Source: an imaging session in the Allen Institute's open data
# Serotonin axons in motor cortex light up with licking, with or without water

A thirsty mouse licks a spout, and the serotonin axons in its motor cortex light up. That looks like a reward signal. But in this session the mouse sometimes licked too early and got nothing, and the axons lit up just as brightly. When water did come, they faded sooner. They also gave a sharp burst at the start of trials, even in long runs of failure with no sign of licking. Between these events they rose and fell with the cortical neurons around them.

The mouse was meant to be earning its water by activating one chosen cortical neuron. That cell supplied a second surprise. Its strongest activity came nearly two seconds after the water, too late to earn anything, and it was this late burst that grew during the session.

## The circuit and the experiment

Serotonin reaches the cortex through thin, widely branching axons from the raphe nuclei of the brainstem. What they tell the cortex is debated. Serotonin neurons of the dorsal raphe are activated by sucrose, food and social contact, which suggests that they report reward (Li and colleagues, Nature Communications, 2016). Their axons in visual and frontal cortex respond when a mouse starts to run and follow pupil size, which suggests arousal (Yogesh and Keller, Peer Community Journal, 2025).

This adult female mouse carried a red calcium sensor, jRGECO1a, in cortical neurons. A virus aimed at the dorsal raphe put a green sensor, axon-targeted jGCaMP8s, into cells that make the serotonin transporter. A two-photon microscope recorded both colours about 19 times a second for 31 minutes, with a shift of focus about 11 minutes in. The field was 0.56 mm wide and lay 100 µm deep in primary motor cortex, near the top of layer 2/3. It held 74 active neurons and several long stretches of axon.

The task was a brain-computer interface. Each trial began with the spout withdrawing and a tone sounding. The fluorescence of one cell, the conditioned neuron, then drove the spout toward the mouth. If the spout arrived within 10 seconds, the next lick released water, and the following trial waited until the neuron had quietened. The mouse succeeded on 94 of 150 trials. The task was made harder twice, around trials 18 and 42, until the neuron had to rise about six times as far above threshold for the same command to the spout. The water valve's opening time was also lengthened, from 0.35 to 0.75 seconds, over the first third of the trials.

Activity below is fluorescence in percent above rest, and changes are in percentage points, with ± giving the standard error. The two sensors differ, so their percentages cannot be compared with each other, and the axons' faint resting glow makes their scale approximate. All measurements come from this one session.

## The axons carry one signal, and the cortex shares it

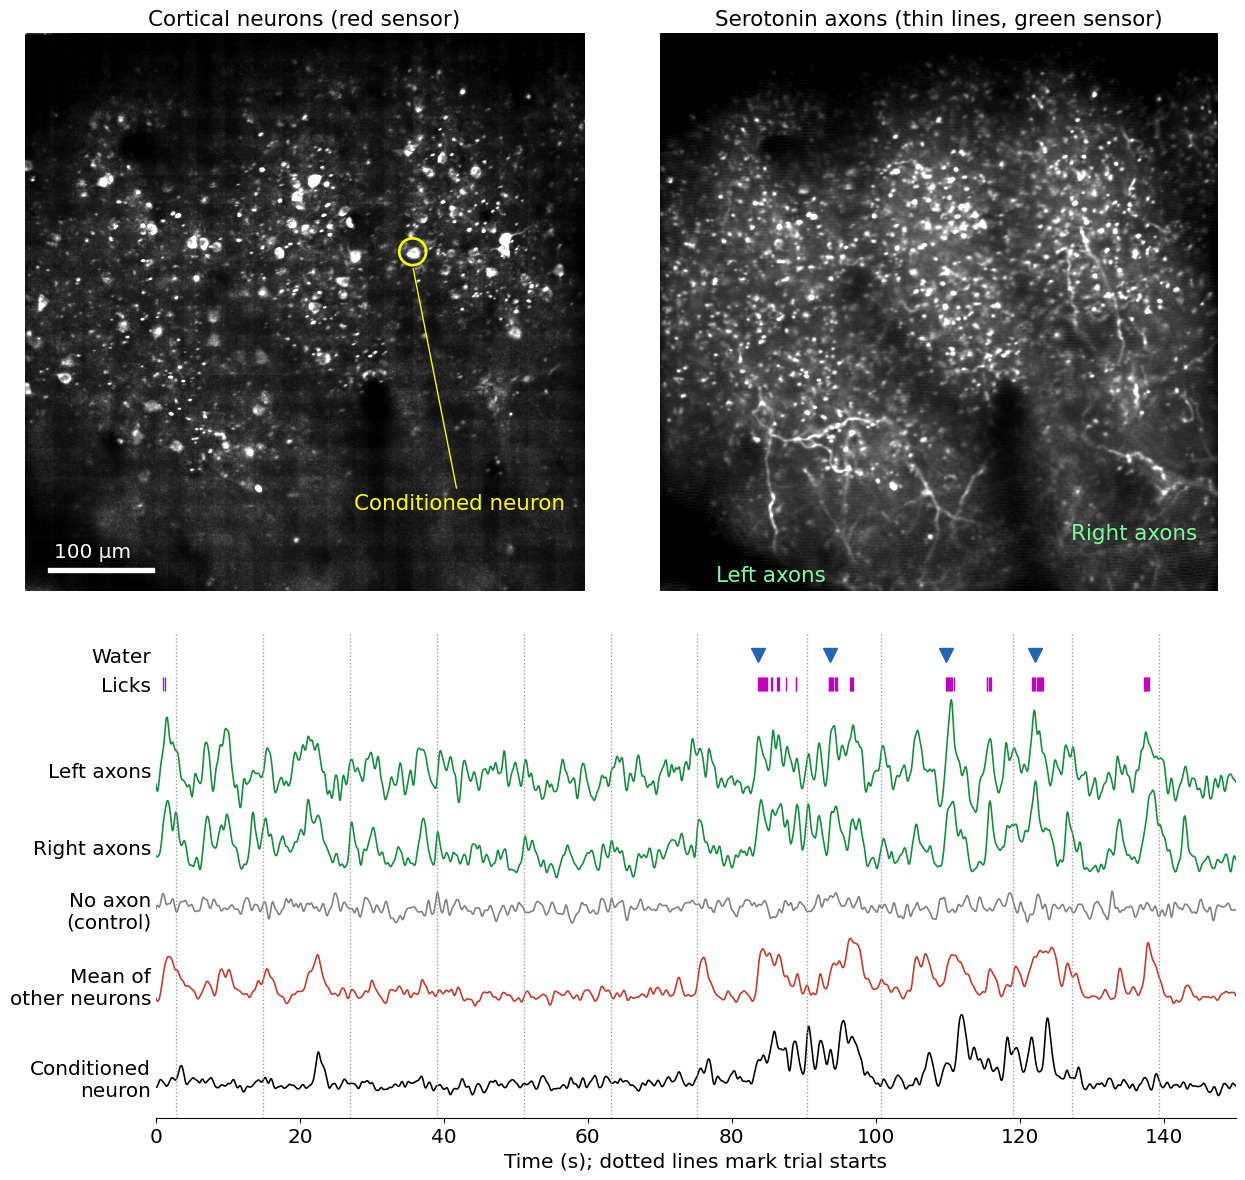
The thin lines in the right-hand image are the axons. The bright specks are fluorescent granules that show in both colours. The traces cover a string of failed trials followed by four rewards.

Axons on the left and right of the field, centred about 340 µm apart, rose and fell together, with a correlation of 0.71. That is about as high as their measurement noise allows: corrected for noise, it is close to 1. They stayed correlated, at 0.52, while the mouse was still and no trial was starting. They may be branches of a single raphe neuron, or of several that fire together. Either way, distant parts of this patch of cortex received the same message.

The average of the surrounding cortical neurons followed that message closely, also with a correlation of 0.71, although a typical single neuron reached only about 0.2. Common responses to trial events, licking and movement explained only part of the link, since 0.47 remained without them. The axons led by about 50 milliseconds, too little to interpret with two different sensors. Neurons lying beside a visible axon followed it no better than distant ones did. The probable mechanism is a shared drive, related to arousal and movement, that reaches raphe and cortex together.

Thin axons can seem active when the brain merely moves, but that does not explain this signal. Of 59 small patches lying on axons, 57 brightened with licking, including all 21 that had become dimmer when the focus shifted. The granules, which should be just as sensitive to movement, did not brighten. Stray light did brighten the green image during trials, so the background is subtracted throughout. Patches without axons, treated the same way, were left with no response to trial events and no correlation with the neurons (0.01).

## Water does not raise the axons' response, which fades as the mouse drinks

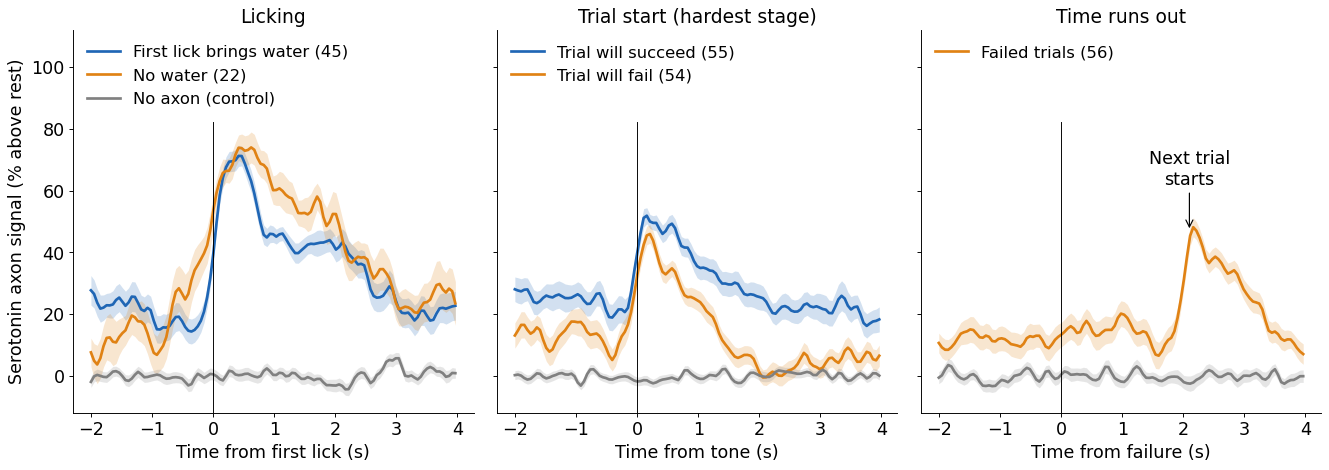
The approaching spout came within reach of the tongue before it was close enough to pay out, so some licking went unrewarded. In 45 bouts whose first lick brought water, the axons averaged 60 ± 2% above rest over the next second. In 22 bouts with no water, they averaged 69 ± 3% (left panel). The dry bouts did this with fewer licks, typically four against nine.

The two kinds of bout started alike and parted after about half a second. The fall after water was not simply the end of licking. In 63 bouts the mouse was still licking, six or seven times a second, 0.6 to 1.1 seconds after it began. If the first lick had brought water, the axons had by then dropped to 47 ± 4%. If water had not yet come, they stood at 78 ± 5%. The gap was present both before and after the focus shift.

Other moments in the task agree. On 28 occasions water arrived when the mouse was already licking, and the axons did not rise further. They changed by −7 ± 3 points over the next second, with the fall coming in its second half. On 12 trials the spout arrived but the mouse waited more than 1.5 seconds to lick. The axons dipped during the wait and then jumped by 56 ± 7 points with the lick. Nor did they mark failure: when time ran out, they changed by only 4 ± 3 points (right panel). In the hardest stage, the first reward after a failure drew the same response as a reward after a success.

Trial events, licking and brain motion together predicted about half of the axons' variance in held-out stretches of the recording. Motion alone was responsible for 9 to 18 of those points, depending on how it was measured, licking for at most 6 and the trial start for 2, and most of the rest was shared. Water added no more than 1 once movement was known.

These axons therefore probably receive a signal tied to acting, or to the arousal that goes with acting. The brain, displaced at the start of a bout, settled back as they faded, so the mouse may simply stop straining toward the spout once it is drinking. This does not rule out every kind of reward coding. A mouse that licks presumably expects water, so the axons could be reporting an expectation that ends when the water comes. The sensor might also be near its ceiling during licking and hide a small extra response. What the session shows is that a large rise at the moment of reward needs no reward.

## The axons answer the trial start even without licking

The axons rose by 22 ± 2 points at the start of a trial (middle panel), with an increase on 79% of individual trials. The burst peaked 0.15 seconds after the tone and had fallen by half at about 0.7 seconds. Its rise was already half complete when the tone sounded. The likely trigger is therefore the sound or feel of the spout withdrawing, which began 0.18 seconds earlier.

The burst said nothing about what would follow. In the hardest stage it measured 23 points before successes and 24 before failures. It did not fade with repetition either, measuring 19 points in the first third of the session and 24 in the last.

The most telling cases are 25 trials deep in runs of failure, when no lick touched the spout on that trial or the one before. The axons still rose by 32 ± 4 points. Licks at a distant spout would not register, but the brain shifted less than a tenth as far as it does when licking begins. So licking is not their only input. A reasonable guess is that a fast alerting pathway excites these raphe cells whenever something abrupt happens, whether or not the animal then acts. Small movements of the whiskers or face could have gone unnoticed.

## Cortical neurons divide into a licking wave and a later wave

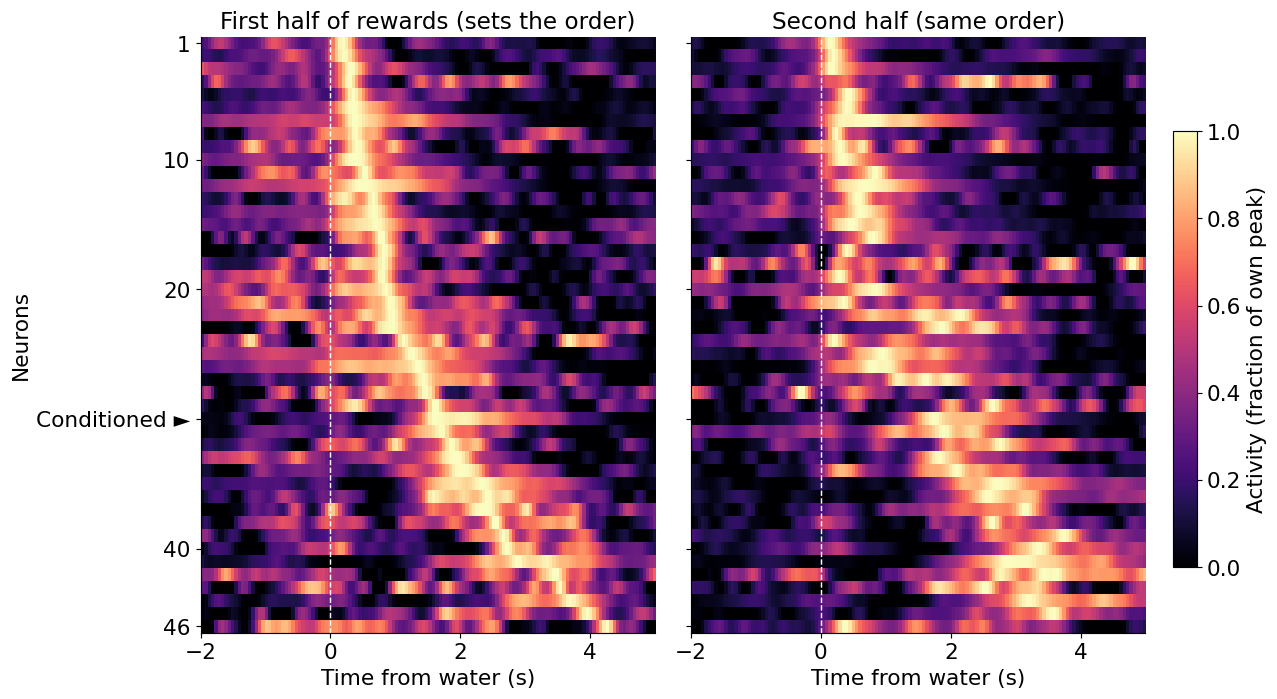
The axons carried one signal, but the neurons divided the seconds around a reward among themselves. Of the 74, 28 (38%) became more active at the start of licking. Another overlapping group of 25 (34%) was active 1.5 to 3.5 seconds after the water, and seven cells belonged to both. Fourteen (19%) rose at the trial start. Only four showed a decrease at any of these times. These counts are cautious: with a milder correction for the glow of surrounding tissue, the licking group grows to 44.

Cells that belonged only to the licking group typically peaked 0.4 seconds after the water. Cells that belonged only to the late group peaked at 2.5 seconds, well after the bout had ended, usually at about 1.1 seconds. The two kinds were intermingled, with no clear clustering.

Neither wave needed water. The licking cells reached 23% in dry bouts and 20% in rewarded ones. The late cells, leaving aside the conditioned neuron, reached 16% after dry bouts and 18% after rewarded ones. The two waves probably reflect successive movements, first the tongue and then perhaps a change of posture or a wipe of the face. That second part is a guess, because no video was available.

The cells kept their places. The figure orders the 46 cells of the two waves by their timing in the first half of the rewards, and the order largely holds in the second half. Forty-one kept their preference for the early or the late period. The typical peak moved by 0.26 seconds, no more than it did between alternate trials. The strength of the preference correlated at 0.84 between halves, against 0.93 between alternate trials, which leaves room for a little drift.

## Movement recruits many neurons, and some follow no task event

The mouse sat in a tube and could not run, so small jolts of the brain are the only record of fidgeting. Away from licking, 33 of the 74 neurons (45%) became more active with these jolts, and at most two became less active. The links were modest, with a typical correlation of 0.16, compared with about 0.5 for the axons, which followed the jolts by 0.15 to 0.2 seconds. Cells sliding in and out of focus should give changes in both directions, so the lopsided result points to real excitation during movement.

Twenty-two neurons (30%) responded reliably to none of the three task events. Fifteen of them were in the half of the population with weaker signals, where a response could be missed. The other seven had clear, often large bursts at irregular times, and three of those seven followed the jolts. Such cells may serve movements that the task never measured.

## The conditioned neuron grew stronger at the wrong moment

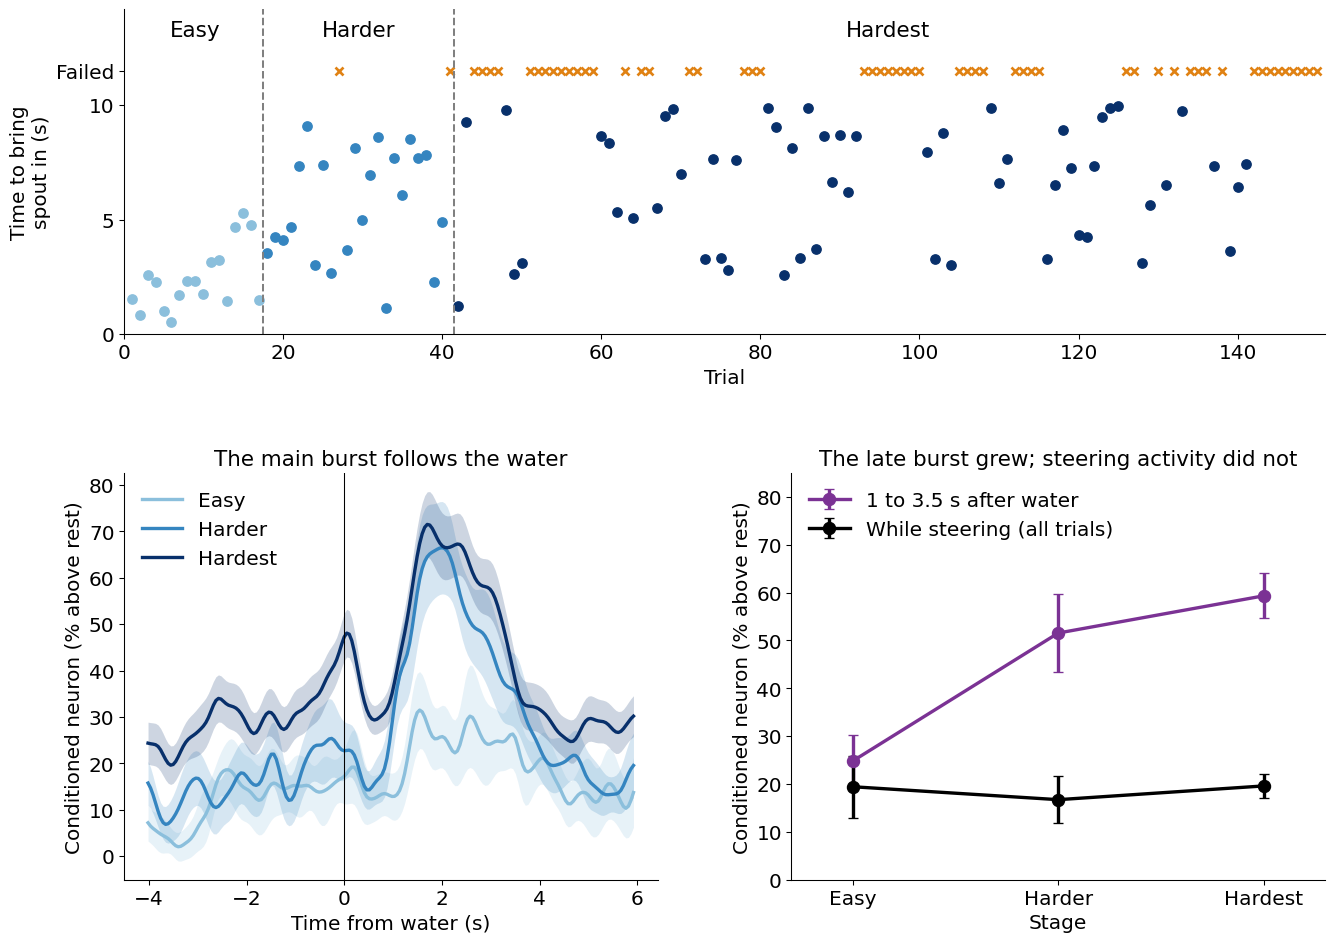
The mouse succeeded on all 17 easy trials, 22 of 24 harder ones and 55 of the 109 hardest. The typical successful trial lengthened from 2.3 to 5.5 to 7.3 seconds. Early success did not require much. The threshold lay within the neuron's resting noise, so the spout crept forward even when the cell was quiet, and 21 of the first 39 successes came without a large burst.

In published work on this task, mice learn within minutes to raise the conditioned neuron's activity, more than that of its neighbours, in the moments before reward (Daie and colleagues, bioRxiv preprint, 2026). This cell showed no overall gain while it could steer the spout. It averaged 19%, 17% and 20% across the three stages, and successful trials did not get faster within the hardest stage. On successful trials alone it did rise, from 19% to 35%, as the curves before the water reflect. But a harder task admits only the more active trials as successes, so that rise is not evidence of learning.

The neuron belonged to the late wave. It dipped while the mouse drank and then peaked 1.7 seconds after the water, so this was a fresh burst and not the tail of the activity that had won the trial. The late burst grew from 25% to 52% to 59% across the stages, mostly before the focus shift. The conditioned neuron gained 35 points, the runner-up 26 and the typical cell between 3 and 4. It was not unique, however. Four cells in five gained something in that period, and two others gained as much relative to their usual fluctuations.

One guess is that reward strengthened the inputs to the right cell, and that those inputs happened to be most active after drinking. A plainer explanation fits equally well. The drops were getting larger over the same trials, and the cell may take part in swallowing or cleaning up after a drink. The session cannot separate the two accounts.

The axons showed no sign of teaching the cell from one trial to the next. The size of their response at reward did not reliably predict its steering activity on the next trial.

## Success came in spells, when the mouse and its axons were more active

In the hardest stage, a success was followed by another 73% of the time, but a failure was followed by a success only 26% of the time. The outcome switched 29 times, where a random order would give about 55. The longest runs of failure lasted nine trials, almost two minutes.

The circuit was quieter in failed trials, and not only because they lacked drinking. Away from licking and from the trial-start burst, the axons averaged 22% above rest in successful trials and about 11% in failed ones. The surrounding neurons differed by 2 to 3 points. The conditioned neuron averaged 26% against about 4%, a difference that the task itself guarantees.

The axons' extra activity came mostly in episodes that went with movement. They spent 19% of this time more than 40% above rest in successful trials, against 9% in failed ones. In the stillest moments the gap nearly closed, to 9% above rest against 6%. Successful trials were ones in which the mouse stirred more, and in which the spout also moved more.

One guess is that the spells come from a loop through behaviour. A reward rouses the mouse, a roused mouse has an active motor cortex, and the conditioned neuron is carried along to the next reward. Alertness that waxed and waned on its own would give runs too. There is no sign that serotonin starts these spells. Once the previous outcome was known, the axons' level before a trial predicted success only weakly.

## What this session adds

In this patch of motor cortex, the serotonin input looked like a broadcast that something had just happened or that the animal was active. Water gave it no extra boost, and it subsided once drinking was under way. That extends the arousal-like behaviour reported in other cortical areas to primary motor cortex during a rewarded task. It need not conflict with the reward responses found in the raphe itself, because the few axons here may come from a single cell. Whether their serotonin changes the neurons around them, or only accompanies the state those neurons are in, would take an experiment that switches the axons on or off.

